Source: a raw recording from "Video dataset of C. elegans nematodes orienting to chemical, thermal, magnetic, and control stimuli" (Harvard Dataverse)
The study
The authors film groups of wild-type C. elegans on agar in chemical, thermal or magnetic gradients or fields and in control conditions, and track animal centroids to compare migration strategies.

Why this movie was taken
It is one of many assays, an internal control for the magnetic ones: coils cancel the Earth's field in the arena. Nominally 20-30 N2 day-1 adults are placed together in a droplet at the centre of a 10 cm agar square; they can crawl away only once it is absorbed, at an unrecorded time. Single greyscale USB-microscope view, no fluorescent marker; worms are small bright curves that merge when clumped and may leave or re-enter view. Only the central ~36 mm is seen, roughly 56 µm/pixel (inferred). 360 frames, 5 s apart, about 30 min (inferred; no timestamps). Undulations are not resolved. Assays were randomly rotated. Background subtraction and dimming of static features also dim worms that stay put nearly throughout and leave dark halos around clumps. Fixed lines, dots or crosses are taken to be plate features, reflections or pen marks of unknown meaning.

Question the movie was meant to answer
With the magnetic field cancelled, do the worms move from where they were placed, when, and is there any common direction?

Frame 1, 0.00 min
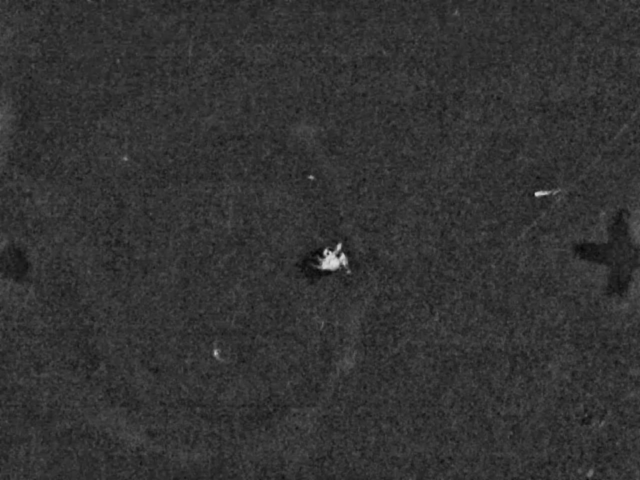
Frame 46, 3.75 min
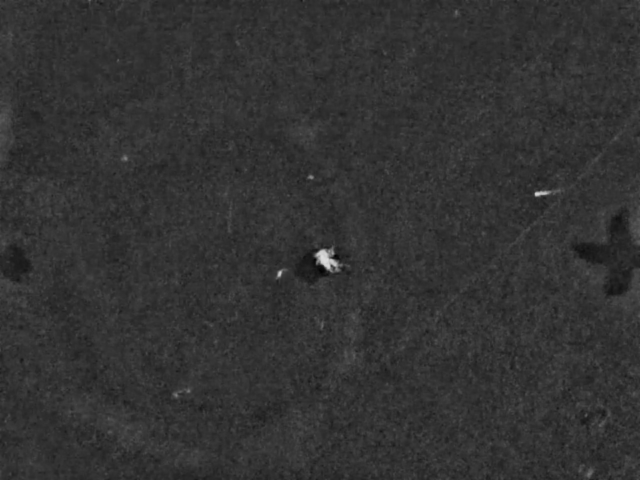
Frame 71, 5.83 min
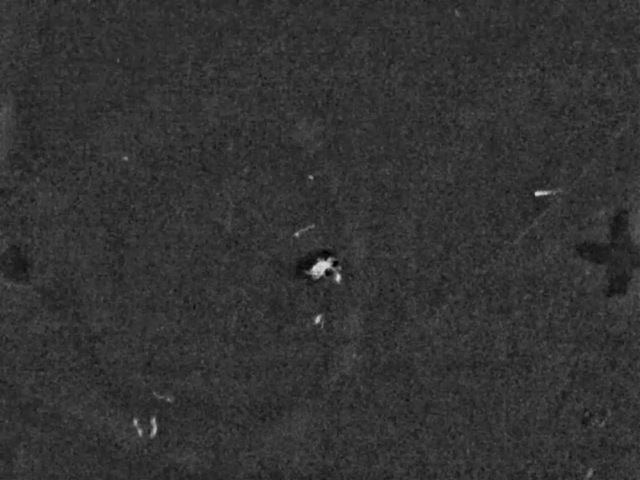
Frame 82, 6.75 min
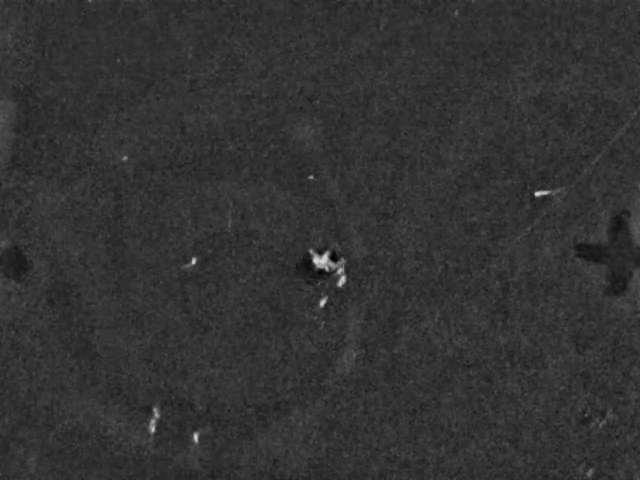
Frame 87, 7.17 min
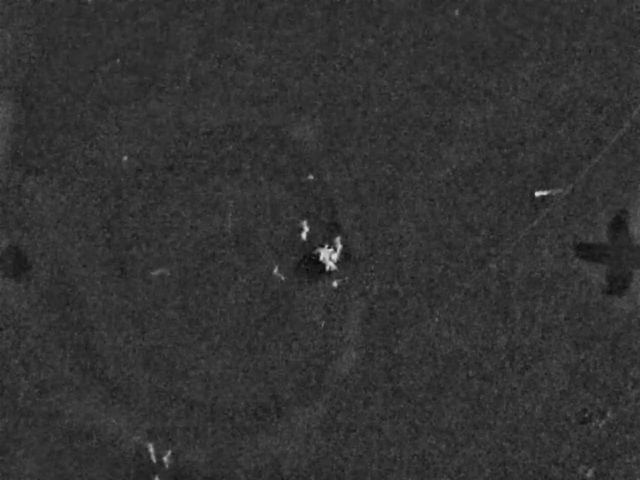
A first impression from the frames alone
Departures favour one side although the Earth's field is cancelled. Seen: by my running count about 20 of 23 worms that passed 8 mm did so on one side, and 13 of the first 14 within roughly one quadrant. Single headings wander and reverse, so the bias lies in where worms end up rather than in held courses. Inference: a non-magnetic shared cause (uneven drying, tilt, light, warmth, odour, following) could produce an apparent common direction, which matters for a control. Worms are not independent and re-entries blur the count, so chance clustering remains possible.

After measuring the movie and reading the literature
Worms left mostly one way without magnetic field
On one control plate with the Earth's magnetic field cancelled, 22 of 25 worm departures fell in one half of the plate; five comparable plates mostly leaned less or had too few departures to judge, and the cause is unknown.

On this one plate, worms leaving the drop in a cancelled field went mostly to one side. Hand tracing gives 25 outward crossings of an 8 mm circle, three of which turned back; 22 of 25 fall in one half-plane, mean 213 deg (image lower left), resultant 0.63. A separate automatic tracker gives 24 crossings, 211 deg and 0.67. The first 14 were tightest: 12 or 13 of 14 in a 90 deg sector. The reader's counts are close to right.

Processing is an unlikely source. Noise is even, pasted worms are found about equally on all sides at full and half brightness, with a small lower-left advantage only for very faint ones, drift is negligible, and the 8 mm circle lies inside the view. Background subtraction dims only worms that stay put. I worked on single frames for tracking; colour-timed projections served only to follow paths.

The cause is untested: it would take plate rotation or single releases. The direction of the first 14 exits predicts the later 11 (8 of 11 within 90 deg, p=0.023), but not significantly if worms leave in threes (p=0.11). Successive exits are no more alike than shuffled ones, in a test that would have detected consecutive groups. These favour a local, non-magnetic asymmetry of this plate, about 45%, over interacting worms with a chance direction, about 30%.

Several measurements count against a cue. Ring occupancy has no bias in frames 151-225, and the bias is weak at 60 px. It looked stronger further out, but 21 tracks compared with themselves show no steering toward the common direction (12 toward, 9 away, p=0.52), so I withdraw that argument. Groups of three or four would produce such a plate somewhere among six in 10-28% of cases.

Nor is it a property of the condition. None of five other plates clearly repeats it; NF5 may (11 of 11 in one half-plane, but R ranges from 0.26 to 0.68 with the criterion), two field-cancelled plates and one sham plate are not significant, and one sham plate has five exits. All four field-cancelled means lie on image left (p=0.02), but this was post hoc, and p is 0.10 without this plate.

The nearest opened paper, PMC9985618, already treats plates as the unit because worms influence one another, and finds no significant common direction across 26 zero-field plates. PMC5898909 agrees, and singly tracked worms share no plate direction (PMC3818405). What remains is one time-resolved example. The source preprint could not be read.

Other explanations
1. Non-independent worms with a direction set by chance (joint departures or lasting trails), about 30%. For: groups of 2, 3, 4 give such an R on 0.4, 1.7, 5% of plates, and in any of six plates on 3, 10, 28% (groups of 5, 12% per plate). Against: no serial similarity; that test does not address older trails.
2. A cue fixed in the image frame and shared by plates, about 15%. For: 4 of 4 field-cancelled plate means at image left (169-235 deg; p=0.02, post hoc). Against: p=0.10 for the other three field-cancelled plates, 0.24 for the other five plates, and 0.10 for all six; image orientation relative to the room is unknown.
3. Agar tilt, about 5%: the off-centre ring (read by me as a reflection, centre placed by eye) is near the exit mean here (196 deg), but not across six plates (permutation p=0.30; opposite in NF2 and CC7).
4. Residual magnetic field, about 3%: not testable.
5. Independent worms and chance, about 2%: best-half-plane p=0.002 before counting six plates and the choice of this one for its appearance.
6. Unequal visibility or frame edge: unlikely; see checks.

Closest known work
Nearest, PMC9985618 (opened at passages): N2 from the plate centre in near-zero field; worms can influence each other, so plates are the unit; plate means r=0.301, n=26, p=0.094. Same: zero field, plate vectors, same caution. Differs: worms scored at the plate edge, no tracking of exits. Left as new: only the time-resolved exits of this one plate.
PMC5898909 (opened at passages): antiparallel-current controls, plate means r=0.10 and 0.11, n=24 each, no common direction.
PMC4525075 (opened at passages): same laboratory; field-cancelled animals 'migrated randomly'; individual plates not shown in the passages read.
PMC5898907 (opened at passages): coil randomly re-oriented before each assay; fan used against thermal gradients.
PMC3818405 (opened at passages): individually tracked worms off food; no apparatus bias, no correlation among 26 same-plate pairs. Differs: no group.
PMC10940270 (not opened; listing): aggregated movement of other nematodes in sand.

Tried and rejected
First tracker (20 px link limit) broke most paths, since worms move about 18-20 px per frame; replaced by hand tracing and a 36 px tracker, which agree. Weak steering accumulating with distance: proposed in my first draft, withdrawn because paired tracks do not show it. Tilt: fails across plates. Consecutive following: not seen. Unequal visibility: not supported by injection (a first attempt ran out of memory). LINMTX movies not opened; the five-movie limit went to controls.

